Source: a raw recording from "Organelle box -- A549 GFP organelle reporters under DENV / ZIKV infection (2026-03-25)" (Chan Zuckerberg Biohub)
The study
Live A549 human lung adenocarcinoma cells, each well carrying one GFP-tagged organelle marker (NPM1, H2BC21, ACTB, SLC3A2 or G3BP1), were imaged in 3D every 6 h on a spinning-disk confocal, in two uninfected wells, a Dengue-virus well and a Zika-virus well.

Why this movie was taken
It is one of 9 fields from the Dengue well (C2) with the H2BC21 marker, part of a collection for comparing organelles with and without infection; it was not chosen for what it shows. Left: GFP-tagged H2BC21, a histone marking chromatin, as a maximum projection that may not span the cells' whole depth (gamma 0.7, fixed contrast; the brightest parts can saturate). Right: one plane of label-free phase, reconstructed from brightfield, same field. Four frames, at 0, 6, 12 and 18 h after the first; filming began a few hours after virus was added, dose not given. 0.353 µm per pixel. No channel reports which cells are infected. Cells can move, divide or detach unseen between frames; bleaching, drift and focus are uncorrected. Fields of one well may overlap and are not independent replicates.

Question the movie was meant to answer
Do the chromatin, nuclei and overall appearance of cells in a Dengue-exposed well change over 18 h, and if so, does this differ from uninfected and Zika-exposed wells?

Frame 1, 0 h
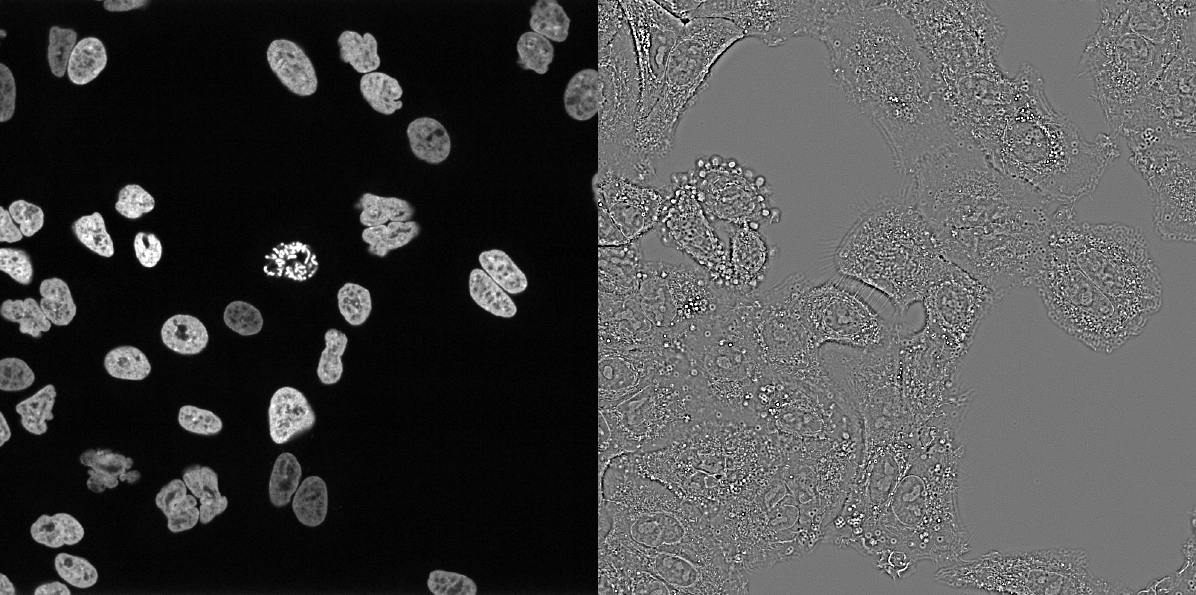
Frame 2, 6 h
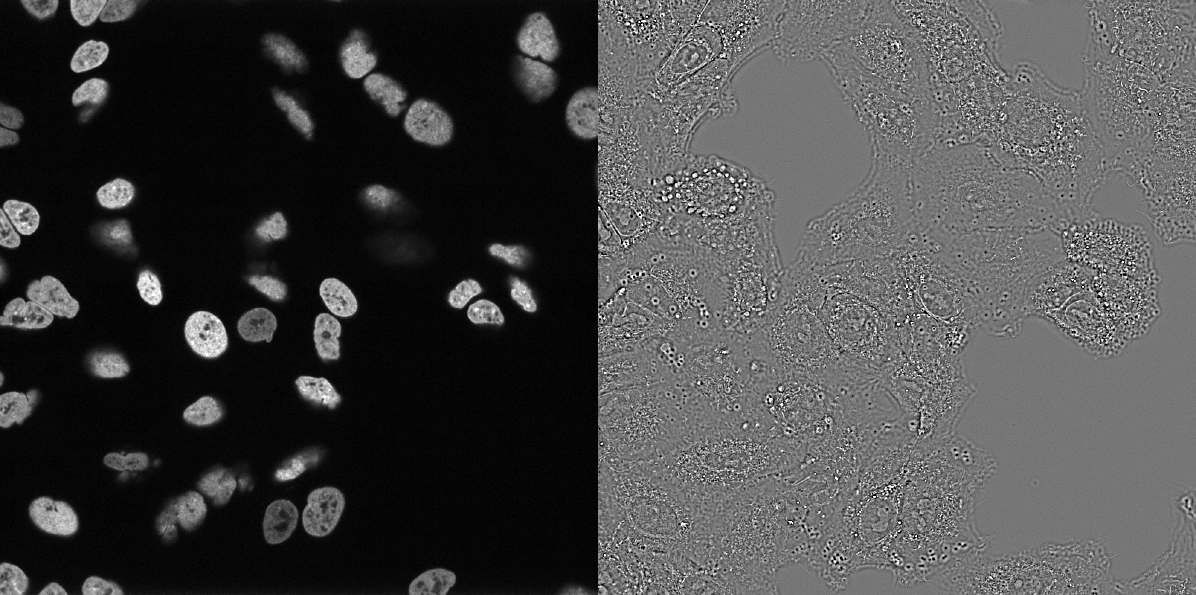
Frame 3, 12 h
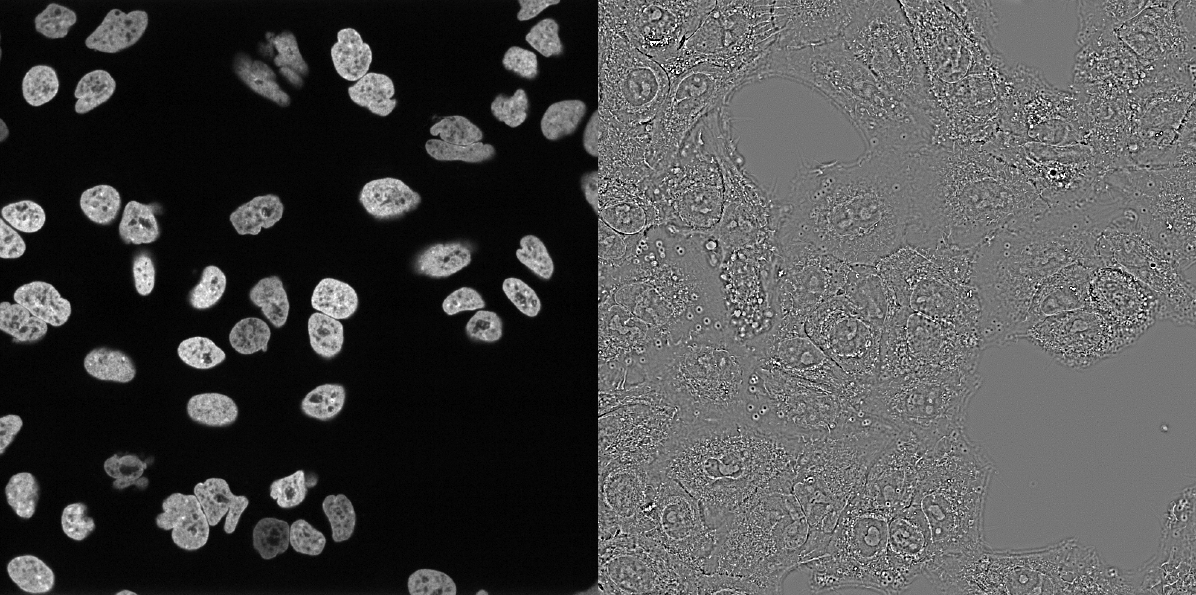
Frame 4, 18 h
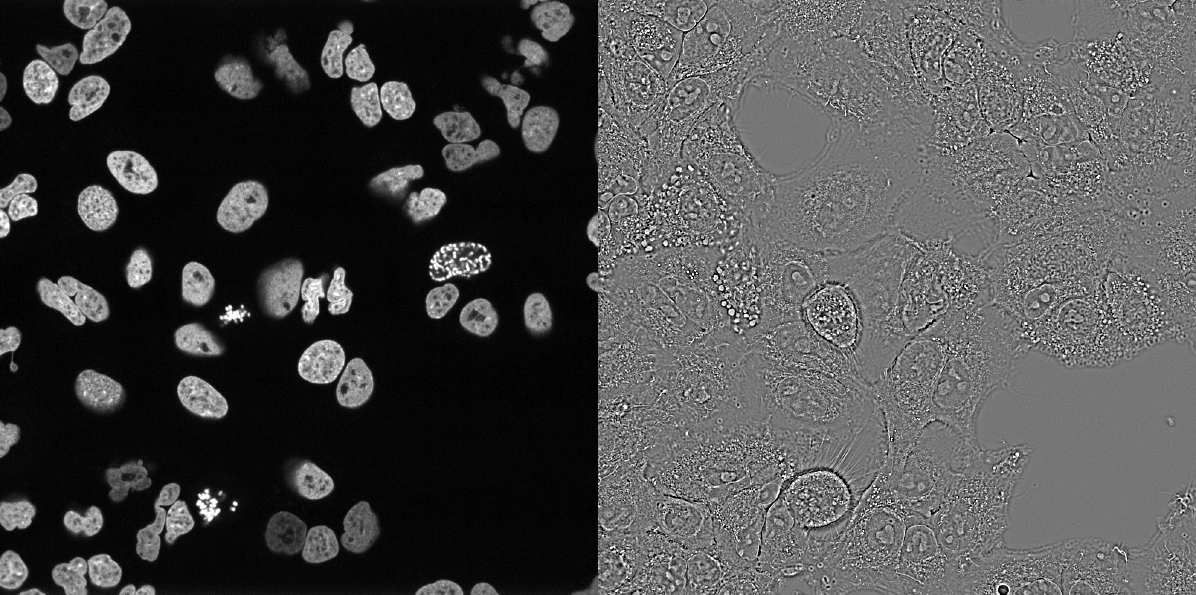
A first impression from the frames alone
A nucleus under the body-packed cell has coarse speckled chromatin with few clear nucleoli at 18 h. At 18 h the nucleus lying within the packed cell is finely and evenly mottled, with no large nucleolar void, unlike its neighbours; the nucleus nearest this position at 12 h looked smoother. This is the only place where an odd cytoplasm coincides with an odd chromatin texture. Early prophase would look similar and is the leading ordinary explanation, but a stressed cell with reorganised heterochromatin or dispersed nucleoli is possible. It qualifies the notes' view that interphase texture stayed normal.

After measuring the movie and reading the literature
One finely speckled nucleus, probably ordinary cell cycle
One nucleus in a Dengue-exposed well (1 of 29 measured in its frame) became finely and evenly speckled by 18 h, but phase patches that look like nucleoli remain and loosely similar speckling occurs in uninfected cells, so it is probably an ordinary nucleus, perhaps preparing to divide, and its cause is untested.

The tests that would decide the cause cannot be run: 18 h is the last frame and there is no z-stack, phospho-H3, nucleolar or viral marker. What follows is one nucleus.

It does look different. At 18 h the nucleus at about (97,208) has an even, fine H2B grain and no large dark hole; it ranks 1st of 29 usable nuclei in its frame and 5th of 592 in six movies on fine-to-coarse contrast. The nucleus 5-6 pixels away at 12 h, very probably the same, was smoother. The change is in all four quadrants at similar brightness and sharpness. 'Coarse' is wrong: coarse contrast is the lowest in the frame.

Loss of nucleoli is not supported. Two bright phase patches that look like nucleoli are there at 12 and 18 h. What closed is the dark void in the GFP, and a maximum projection can close it when chromatin lies above or below. The patch score rises with nearby bodies, so it is not proof.

The link with packed cytoplasm is weak. The same nucleus was smooth at 0 and 6 h with about as many bodies around it (13, 10, then 4 at 12 h and 11 at 18 h), and a second packed cell at 18 h is not mottled. On the same texture cut, 4 of 257 uninfected nuclei pass (one overt prophase), 2 of 236 Dengue and 0 of 99 Zika; 1 of 22 body-rich and 5 of 570 other nuclei pass, the 1 being this nucleus. Most matches are loose. No other movie of 5 shows the combination.

I favour late G2 or very early prophase, at only about even odds. The nucleus is large, its GFP is 1.77 times the frame median and rose 1.20-fold in 6 h, and published work puts visible nucleolar change late in prophase (PMC8823707). But 46 of 576 interphase-like nuclei are as bright, and two mottled DENV_7 nuclei resembling steps to prophase have no phase patches, unlike this one. Ordinary interphase variation seen in projection is nearly as likely (38%).

Dengue capsid binds histones (PMC3164731), so a viral effect is possible in principle, but whether this cell is infected is unknown and one nucleus cannot show it. Neither the record nor the search for a source paper reports it. Interest is low.

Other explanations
1. Ordinary interphase variation, including S phase, with chromatin above or below the nucleoli filling their voids in a maximum projection: about 38%. For: phase patches stay while GFP voids close; 3 non-prophase uninfected nuclei pass the same cut. Against: 1st of 29 in frame; most numerical matches have bigger holes. Not testable without the z-stack.
2. Stress or infection-linked chromatin change tied to the packed cytoplasm: about 5%. Against: the tracked nucleus was smooth at 0 and 6 h with 13 and 10 bodies nearby, versus 4 at 12 h and 11 at 18 h; the second packed cell at 18 h is not mottled (fine 0.061); body score barely tracks texture (Spearman 0.15 with ratio). For: 1 of 22 body-rich versus 5 of 570 others pass, but the 1 is the nucleus that raised the question; infection of this cell is unknown, so a delayed effect is not excluded.
3. Focus, display, compression or noise artefact: about 6%. Against: change in all quadrants, similar brightness and sharpness. For: gamma-compressed 8-bit projection, a few-pixel grain, only one frame.
4. Early apoptosis: about 1%; no shrinkage, fragmentation or bright clumps.

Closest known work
Nearest opened: PMC8823707, synchronous prophase entry in chicken DT40; visible nucleolar change comes in late prophase/prometaphase. Same: mitotic entry with nucleoli still visible; differs: cells, synchrony, no virus. PMC10338514 (opened): HeLa mCherry-H2B, chromatin condensation and nuclear shape in late G2/early prophase; same marker type, no virus, no matching texture measure in passages read. PMC3164731 (opened): dengue capsid binds core histones and inhibits nucleosome formation in liver cells; a possible viral route, no speckled live H2B texture in passages read. PMC3966871 (opened): DENV2-infected A549 proteome, mitotic proteins altered; no nuclear imaging in passages read. PMC5709411 (not opened, abstract): Zika disrupts nucleoli in neural cells. Left as new: nothing that one nucleus can establish.

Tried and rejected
Whole-image phase drift gave nonsense shifts; tracked-nucleus shifts of a few px were used. GFP-to-phase pixel correlation in the nucleus was uninformative (-0.06, 0.09). Integrated GFP is not DNA content: focus changed field-wide at 6 h (sharpness 0.24 versus 0.36 at 0 h) and expression varies. Fine/coarse ratio alone also picks smooth nuclei, so a fine cut was added. Positive control: fine contrast finds visible prophase nuclei (0.14-0.24). The phase-patch score is only a rough nucleolus test: ten strongly condensed objects scored 7-24, one at the 90th percentile of its frame. My earlier view that size, GFP and the DENV_7 intermediates clearly favour prophase did not survive a check, and its probability was cut from 70% to 50%.

